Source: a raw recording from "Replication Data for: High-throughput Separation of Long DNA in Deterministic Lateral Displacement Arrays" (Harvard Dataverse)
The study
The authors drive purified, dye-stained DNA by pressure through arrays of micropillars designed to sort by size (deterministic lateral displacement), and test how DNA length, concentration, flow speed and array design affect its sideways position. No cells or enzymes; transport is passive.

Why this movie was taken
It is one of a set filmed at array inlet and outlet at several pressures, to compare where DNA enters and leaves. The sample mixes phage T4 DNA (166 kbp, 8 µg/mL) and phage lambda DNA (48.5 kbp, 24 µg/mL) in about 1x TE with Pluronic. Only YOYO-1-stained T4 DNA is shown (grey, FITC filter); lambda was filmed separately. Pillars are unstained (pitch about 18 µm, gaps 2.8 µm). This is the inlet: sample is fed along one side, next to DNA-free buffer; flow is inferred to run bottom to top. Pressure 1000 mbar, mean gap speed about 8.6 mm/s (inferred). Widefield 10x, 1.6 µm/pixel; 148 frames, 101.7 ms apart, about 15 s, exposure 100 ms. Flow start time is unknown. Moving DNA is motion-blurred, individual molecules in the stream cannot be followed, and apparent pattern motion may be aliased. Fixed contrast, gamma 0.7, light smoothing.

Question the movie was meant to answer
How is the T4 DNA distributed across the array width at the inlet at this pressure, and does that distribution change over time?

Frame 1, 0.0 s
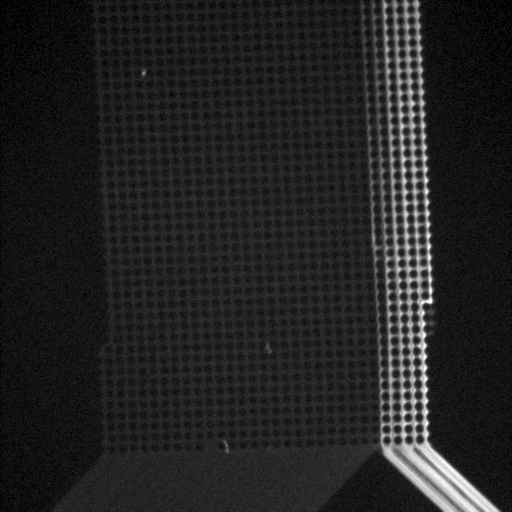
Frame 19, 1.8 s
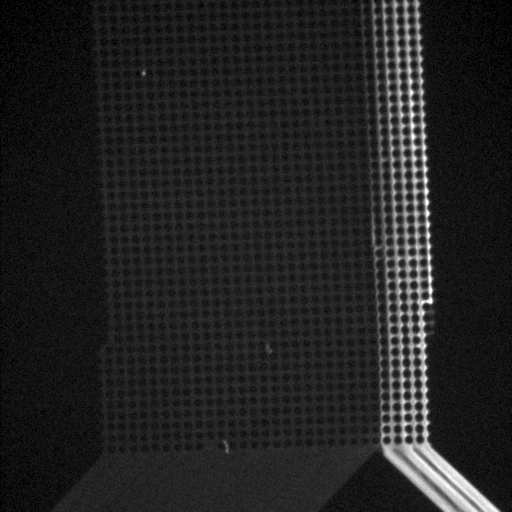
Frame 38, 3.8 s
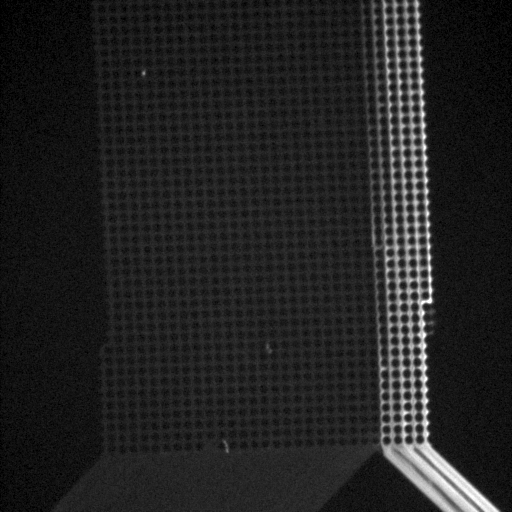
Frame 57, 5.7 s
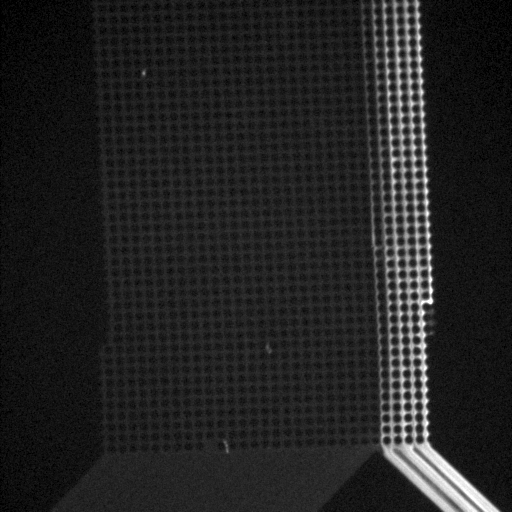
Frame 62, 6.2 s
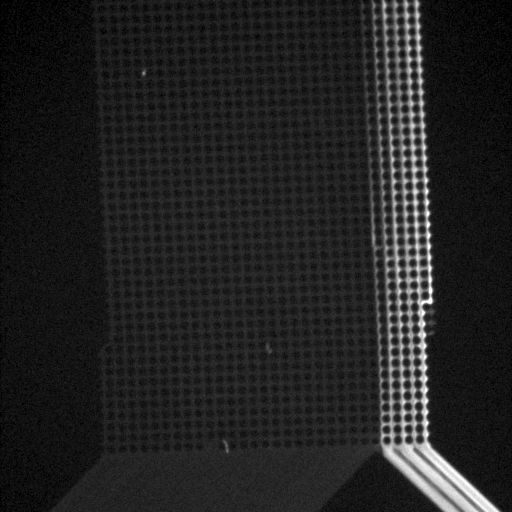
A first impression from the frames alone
Lane-to-lane DNA fluctuations grow as the stream passes through the pillars. The notes measured lane signal varying by about 4 to 9% near the entrance and 9 to 25% at the far end, while the band stays in place. Neighbouring lanes vary almost independently. If patchy supply were only carried downstream, spreading and mixing should flatten it, so growth suggests the pillars create or amplify patchiness through snagging, coil crowding, random lane steps or weak elastic effects. Elastic waves are known for much denser lambda DNA (400 µg/mL, PMC10893274). At 32 µg/mL in total this could be a weaker precursor with long T4 coils, but that is inference. The separate lambda recording shows the same growth, so it is not unique to T4. Exposure averaging could contribute if DNA moves faster, and so is smeared more, near the entrance.

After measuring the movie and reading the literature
DNA stream gets patchier passing through pillars
In all four fast recordings, DNA pumped through a forest of tiny pillars flickers about two to five times more strongly in its inner lanes 0.6 mm downstream than at the entrance; the cause is untested, but a mild instability of the flow caused by crowded DNA fits best.

The decisive tests of cause (beads, diluted DNA, millisecond exposures, direct flow imaging) cannot be run on these recordings. What follows is a firm observation with an inferred mechanism.

If DNA were only transported, it should not arrive downstream patchier than it entered. Here it does. After undoing the display gamma and subtracting background, all four inner T4 lanes at 1000 mbar fluctuate by 4.5-6.1% near the entrance and 8.3-14.3% about 0.6 mm further on, a ratio of 2.09 (1.89-2.34). Noise-free covariance, robust, frame-difference and haze-resistant measures agree, as do both halves of the movie. Across the four fast movies, both DNAs included, 16 of 16 inner lanes grow. Wall lanes do not clearly grow in 4 of 5 movies.

At 100 mbar, 0 of 3 lanes grow over the first 24 rows, against 15 of 16 in the fast movies. But growth as large appears there beyond a clog, so an obstruction can produce it at low speed, and this is one movie.

Two tests narrow the cause. Entrance signals predict at most R2 0.14 of the far signal; a carried pattern with the same smear, frame count and lane shift gives 0.91 or 0.73 in the same pipeline. Most of the fluctuation is therefore made inside the array. Second, the added fluctuation is similar in T4 and lambda, with overlapping intervals in 8 of 8 lane pairs, though lambda molecules are about ten times more numerous (calculated from concentration). Counting noise and T4-specific behaviour are poor explanations. That something shared, such as the flow, fluctuates is inference: the colours were filmed separately.

A weak viscoelastic instability near the overlap concentration fits best (about 45%). The paper gives C/C* of 0.53 and 0.62, mentions instabilities in this very stream and blames entanglement and viscoelasticity; its concentrated T4 streams are stable at 630 um/s and unstable at 8.2 mm/s. Against this, added fluctuation does not rise from 1000 to 3000 mbar, and the lambda rise steepens near a boundary step. Snagging and release, or feed streaks disturbed by the step, remain open. Summed signal grows and neighbours are not anticorrelated, which argues against simple lane exchange.

The nearest paper I opened measured fluctuation strength along arrays of 400 ug/mL lambda and found about 50 rows are needed for waves. What is left as new is modest: irregular growth at a far lower concentration, of similar size in two DNA lengths. The first reader's observation holds; T4-specific crowding is disfavoured, and weak elastic effects lead without proof.

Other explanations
1. Patchy supply merely carried downstream: contradicted as the main cause. A minor carried part exists: best single entrance-to-far correlations are 0.41-0.48 in 3 of 4 fast movies, above the null; T4 3000 mbar (0.305) is not. About 3%.

2. Photon noise, saturation, haze, illumination or exposure averaging: contradicted as main cause. Covariance, contrast and robust measures agree; a frozen pattern keeps a CV ratio of 1.0 under the smear. A change of speed along the lane was not measured finely. About 5%.

3. Geometry and lateral processes in a nearly Newtonian stream: fine feed streaks wandering across lanes, row-shift exchange, boundary-step disturbance. For: added CV is larger toward the dilute edge; lambda growth steepens near the step; wall lane exempt; no rise with pressure from 1000 to 3000. Against: summed band grows too, neighbours are not anticorrelated, and the same step gives no growth over 24 rows at 100 mbar. About 25%.

4. Intermittent snagging and release on pillars or defects. For: stuck objects, growth only beyond the clog at 100 mbar. Against: far-end skew is low in most lanes (one lambda 3000 mbar lane 1.4) and added CV is similar for both lengths. About 22%, and may contribute.

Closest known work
Nearest: PMC10893274 (opened), same group, lambda at 400 ug/mL, C/C* about 4, quadratic, hexagonal and disordered arrays. Its Figure 4 plots fluctuation strength against position along the array; about 50 rows are needed for waves. Same: fluctuations starting up with distance at high speed. Differs: over ten times more DNA, regular waves, no 1/50 row shift. Left as new: irregular growth within ~40 rows at 32 ug/mL, and similar added CV in two DNA lengths.

PMC9611613 (opened; source): same sample and device, stream instabilities and their speed and concentration dependence; no inlet growth measurement.

PMC10603618 (opened by passages): triangular pillars, 400 ug/mL lambda; instabilities above a Deborah threshold; inlet-generated ones fade downstream in one design.

PMC5430809 (abstract only): elastic turbulence in entangled DNA in a rheometer, no pillars. PMC5827740 (abstract and opening only): viscoelastic DLD of particles.

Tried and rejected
Camera noise, saturation, drift, haze, rare bright clumps: rejected as main cause. Processing: frames are consecutive and the whole recording; fixed contrast and 0.5 px smoothing apply equally to all rows, and gamma was undone; 100 ms exposure averaging lowers CV but cannot make a carried pattern grow. Whole-band wobble: sub-pixel, and total signal also grows. Pure advection: rejected by synthetic control, with a positive control of the pipeline. Unit-cell CV maps: too coarse at 1.6 um/pixel to show vortices or shedding. Prediction R2 at 100 mbar: unusable. Saturation at the 100 mbar clog distorts lane 3 there.

